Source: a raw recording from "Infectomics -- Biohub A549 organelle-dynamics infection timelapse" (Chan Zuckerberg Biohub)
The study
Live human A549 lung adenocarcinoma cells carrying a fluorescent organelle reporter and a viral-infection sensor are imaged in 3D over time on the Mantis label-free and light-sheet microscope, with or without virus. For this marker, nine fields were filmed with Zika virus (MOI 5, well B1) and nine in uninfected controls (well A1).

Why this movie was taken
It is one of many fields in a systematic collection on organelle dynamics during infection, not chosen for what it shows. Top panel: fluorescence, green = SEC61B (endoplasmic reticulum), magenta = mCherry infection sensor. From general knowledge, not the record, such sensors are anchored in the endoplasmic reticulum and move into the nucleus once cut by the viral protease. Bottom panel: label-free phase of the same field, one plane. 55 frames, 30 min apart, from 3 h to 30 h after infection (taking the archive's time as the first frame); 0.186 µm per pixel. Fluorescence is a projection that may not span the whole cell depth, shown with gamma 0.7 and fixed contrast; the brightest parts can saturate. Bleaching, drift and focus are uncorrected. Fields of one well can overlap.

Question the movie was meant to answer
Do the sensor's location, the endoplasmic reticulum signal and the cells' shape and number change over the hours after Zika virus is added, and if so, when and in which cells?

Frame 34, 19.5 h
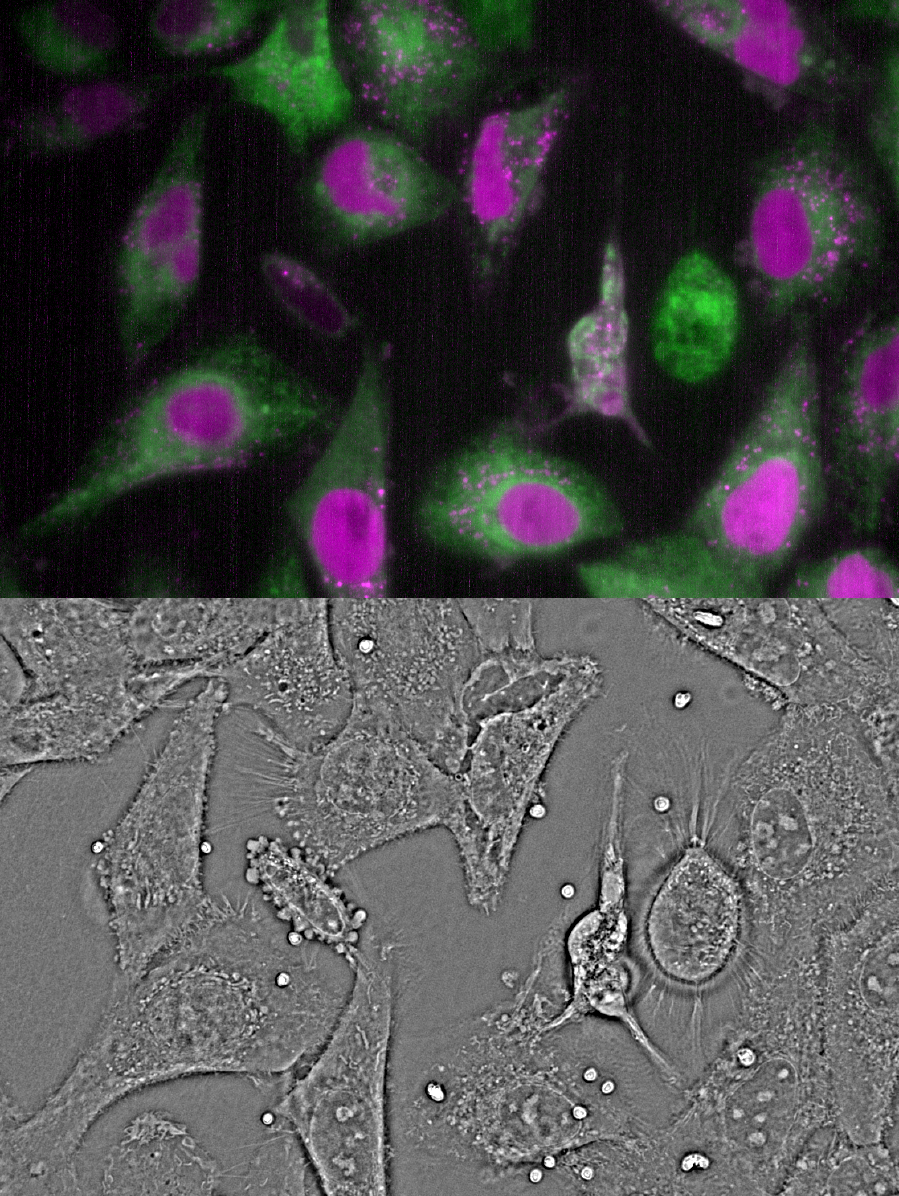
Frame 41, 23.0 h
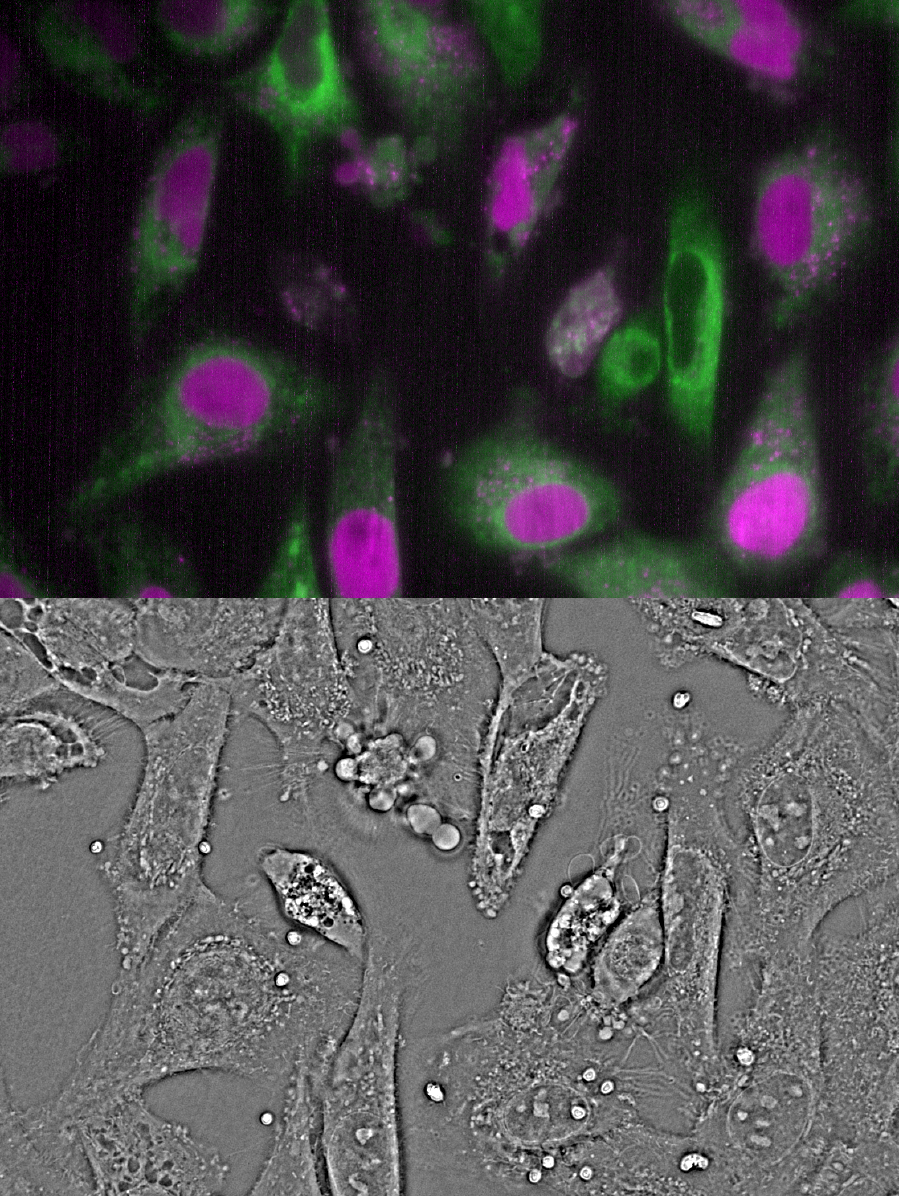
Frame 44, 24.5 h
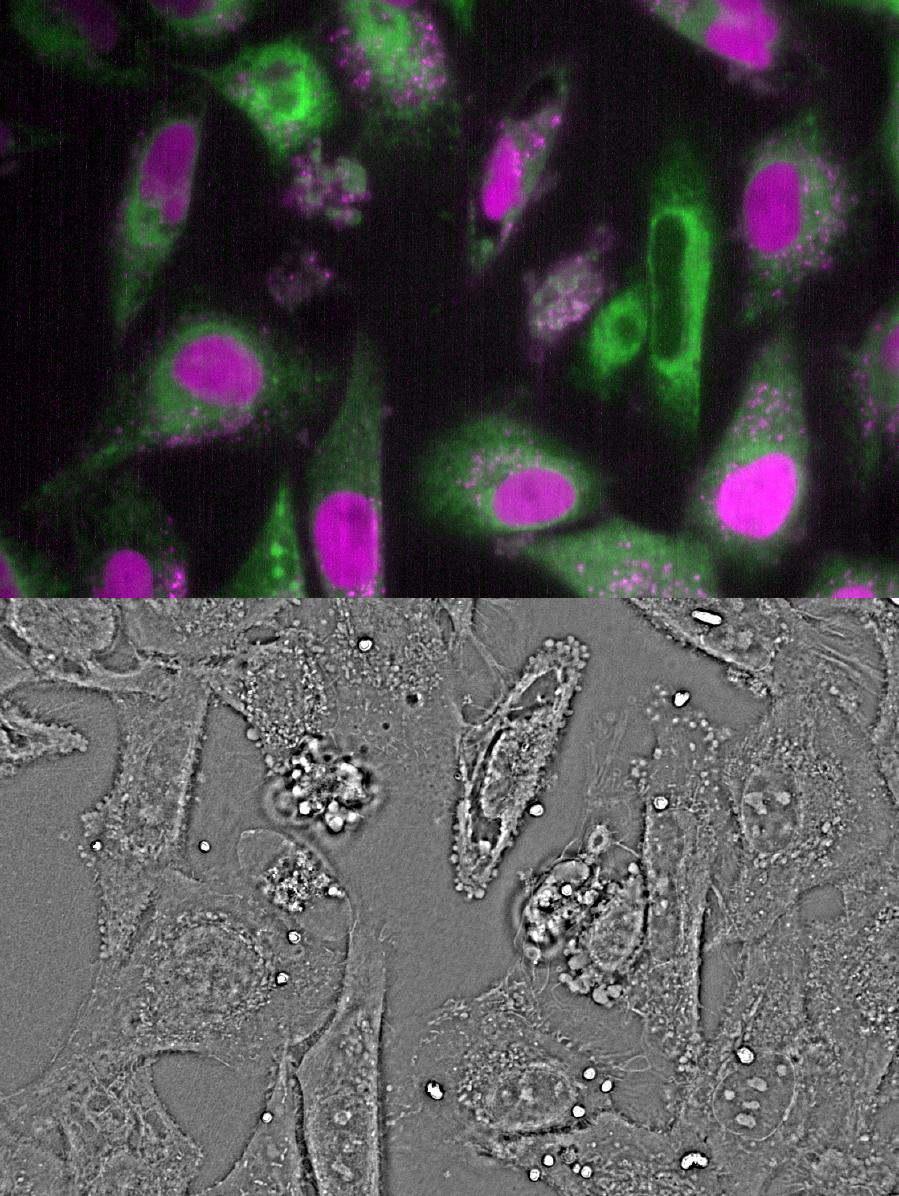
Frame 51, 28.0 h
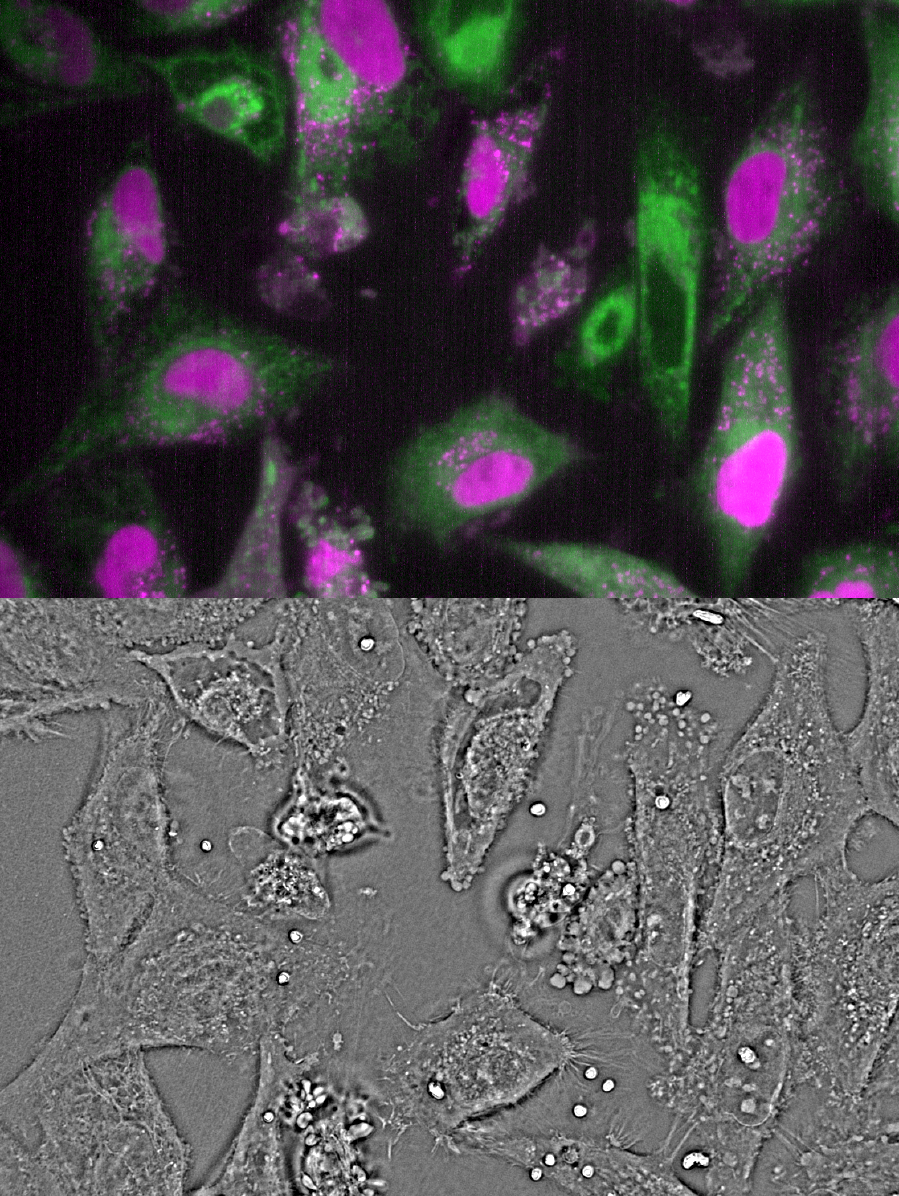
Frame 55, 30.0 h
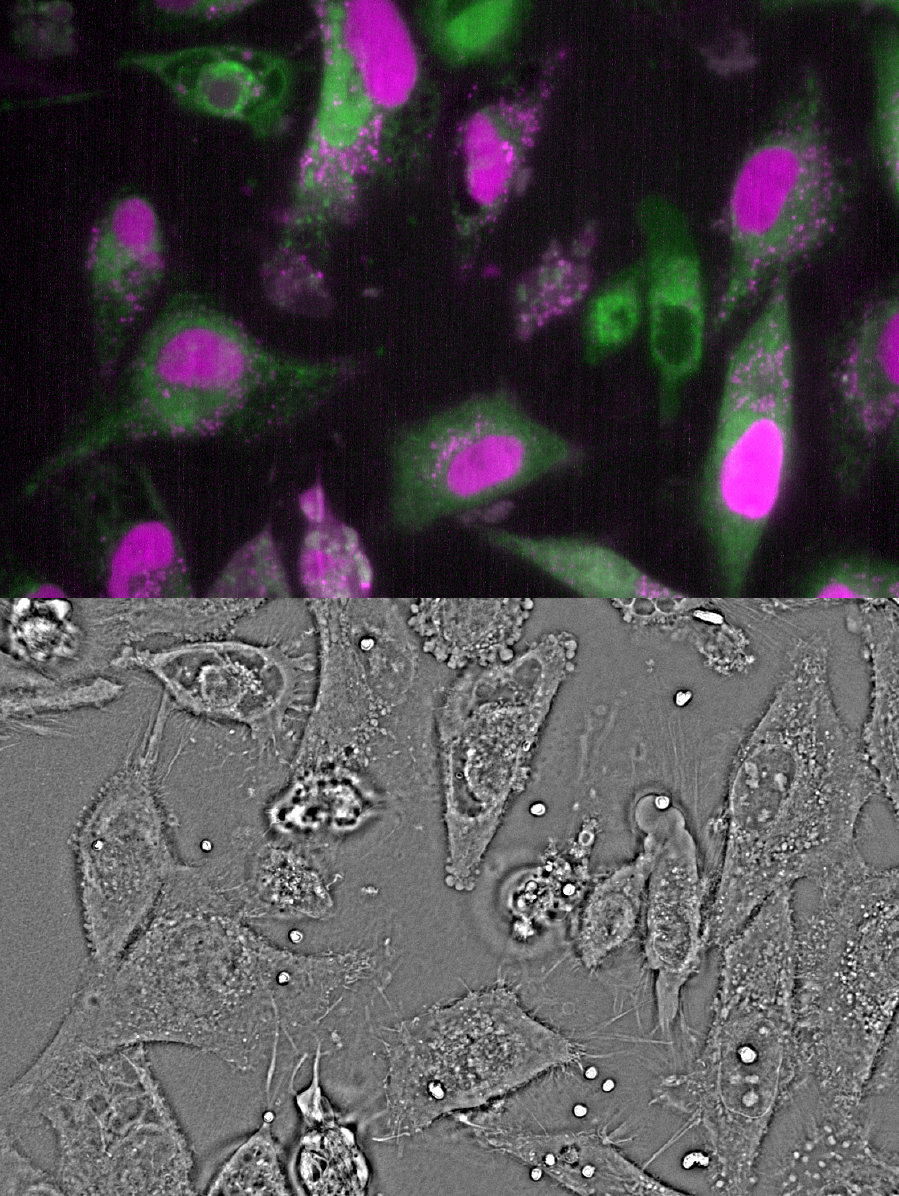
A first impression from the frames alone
A flat cell loses its nuclear mCherry to the cytoplasm and stays that way without rounding. Frames: the cell has a distinct mCherry nucleus until about 26.5 h. By 27.5 h mCherry is diffuse through the still-flat cell, and it remains diffuse to 30 h as the cell pulls back. Neighbours keep filled nuclei, so focus or bleaching alone fits poorly. Persistence for about 2.5 h without rounding weakens mitosis as the cause. Inference: lasting loss of the nuclear barrier or of nuclear import before cell collapse, possibly a different route from the blebbing deaths. It coincides with death of the adjacent cell, and overlap with that cell must be excluded.

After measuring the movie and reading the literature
Infected cell's nucleus leaks its sensor while flat
In one Zika-exposed lung cell, the red infection sensor that had filled the nucleus spilled into the rest of the cell within about an hour and had not gone back two hours later, although the visible part of the cell stayed flat; most of the cell lies outside the picture, so an abnormal cell division cannot be excluded.

First, what cannot be tested. This is 1 cell in 1 movie, its nucleus is always cut by the picture edge, no opened field shows the rest of it, and there is no envelope, DNA or caspase marker. The cause is therefore untested.

A protease-released nuclear sensor stays in the nucleus only while the cell keeps a barrier and active import. The narrow cell's own mCherry-filled nucleus enters the field from about frame 46; the larger nucleus beside it belongs to the spindle cell that blebs in frame 49. Between 27 and 28 h the narrow cell's nuclear strip falls from 0.55 to 0.33 to 0.21 while its cytoplasm rises from 0.11 to 0.16 to 0.21. No return is seen by 30 h. Segmented neighbour nuclei are steady and a dark gap separates the dying neighbour. At 27.5 h the nucleus is half emptied yet outlined and dark in ER; by 28 h it cannot be identified. The left edge of the cell stays put to 30 h, though the tip withdraws.

Mitosis is a close rival. In sibling fields 3 of 3 followed cells that released the sensor and refilled it did so by dividing; two were still flat in the first released frame, all had rounded or contracted half an hour later, and refilling began after about 1-2 h. A fourth cell stayed round and diffuse about 2 h, with intermediate ratios at the start, then burst. So neither the duration nor the half-emptied nucleus excludes an abnormal mitosis, and the vanished ER-dark area and withdrawing tip fit one. Only the unchanged flat base speaks against it, and that is only the visible part.

Projection may not span the cell's depth: it could hide a nucleus and distort the ratio by thickness, but would not easily double the cytoplasmic signal. Half-hour sampling hides the order of events.

I favour barrier or import failure at about 45%, mitosis at about 35% (inference). No clear repeat was found in 4 of 4 other infected movies, but 14 of 26 detector hits, including both control hits, were not inspected. No death of this cell is seen.

The record has no paper. The nearest known work opened, PMC7184752, already describes nuclear reporters discharged before apoptotic shape change; PMC7354628 reports loss of pore proteins in Zika infection. What is left is one incomplete example. Its use is a caution that a sensor leaving the nucleus need not mean that infection is absent. The raw volume, and a field holding the whole body, would decide.

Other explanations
1. Mitosis, possibly delayed or abnormal, with the body rounding below the field edge (about 35%). For: loss of the ER-dark area by frame 51; tip withdrawal with fibres; mitotic cells also release the sensor while still flat (1001 frame 30, 2001 frame 35), and the 2001 cell contracted but stayed angular in frame 36; the round cell of field 000001 (released about frames 49-50, burst frame 54) shows release can last about 2 h and start at an intermediate ratio, though its box was hand placed and crossed by puncta, and mitosis is inferred from its shape. PMC5180086 (abstract only): Zika causes mitosis abnormalities in neural progenitors. Against: visible flat base and left edge unchanged for 2 h.
2. Envelope rupture, mechanical or set off by the neighbour's collapse first seen in frame 49 (about 10%). For: timing, one coincidence. Against: PMC11123513 (abstract only) describes restoration shortly after rupture; none seen here in 2 h.
3. Import loss from viral cutting of pore proteins as sole cause (about 5%). For: PMC7354628. Against: neighbours as full or fuller keep their nuclear signal; the change is abrupt.
4. Measurement: projection, focus, bleaching, overlap, or the nucleus leaving field or depth as the whole story (about 5%). It could account for the missing nucleus from frame 51, and cell thickness could alter the ratio, but not easily for a twofold cytoplasmic rise with stable neighbours.

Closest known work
Nearest, opened (passages): PMC7184752, review of the nuclear envelope in apoptosis: caspase cleavage of pore proteins, caspase-independent early leakiness, and Bax-dependent rupture that discharges fluorescent nuclear proteins into the cytoplasm before apoptotic morphology. Same: a nuclear reporter moves to the cytoplasm ahead of collapse. Differs: passages read are not about Zika; no bubbles resolved and no death seen here. Left as new: only a single, edge-cropped Zika example with a protease sensor, cause unknown.
PMC7354628 (opened, passages): Zika reduces TPR, Nup153 and Nup98 at 24 h, with viral protease implicated in pore-protein cleavage. Differs: Western blot and immunofluorescence in the passages read, no live loss of an NLS reporter.
PMC9640912 (opened, passages): ER-anchored, protease-released NLS reporter filmed live in dengue infection; reports gain of nuclear signal; passages read mention no later loss.
PMC5180086 (not opened, abstract): Zika, mitosis abnormalities and apoptosis in neural progenitors.
PMC11123513 (not opened, abstract): envelope repair after rupture and mitosis.

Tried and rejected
Edge matching to find the cell's body in the other four infected fields: mean correlations at best 0.29-0.60, unstable over time, no convincing overlap. Detector 1 found this cell and one mitosis but missed a mitosis visible by eye; detector 2 gave no output; detector 3 recovered this cell and mitoses in 001001, 002001 and 000001 but gave 26 hits, many false. Eight others were inspected: a round cell that burst, a blebbing cell, cell or nucleus movement, punctate sensor, a division; none a lasting release in a flat cell. Fourteen hits were not inspected, two of them in the control. A flat cell with diffuse sensor in 001001 frames 49-55 showed no filled nucleus in frames 40-48, so it is not a repeat. Width at y=590 merged with the neighbour; only the left edge was used. My first draft said all three mitoses became fully round, gave 24 hits and set the favoured reading at 50-55%; these are corrected here.

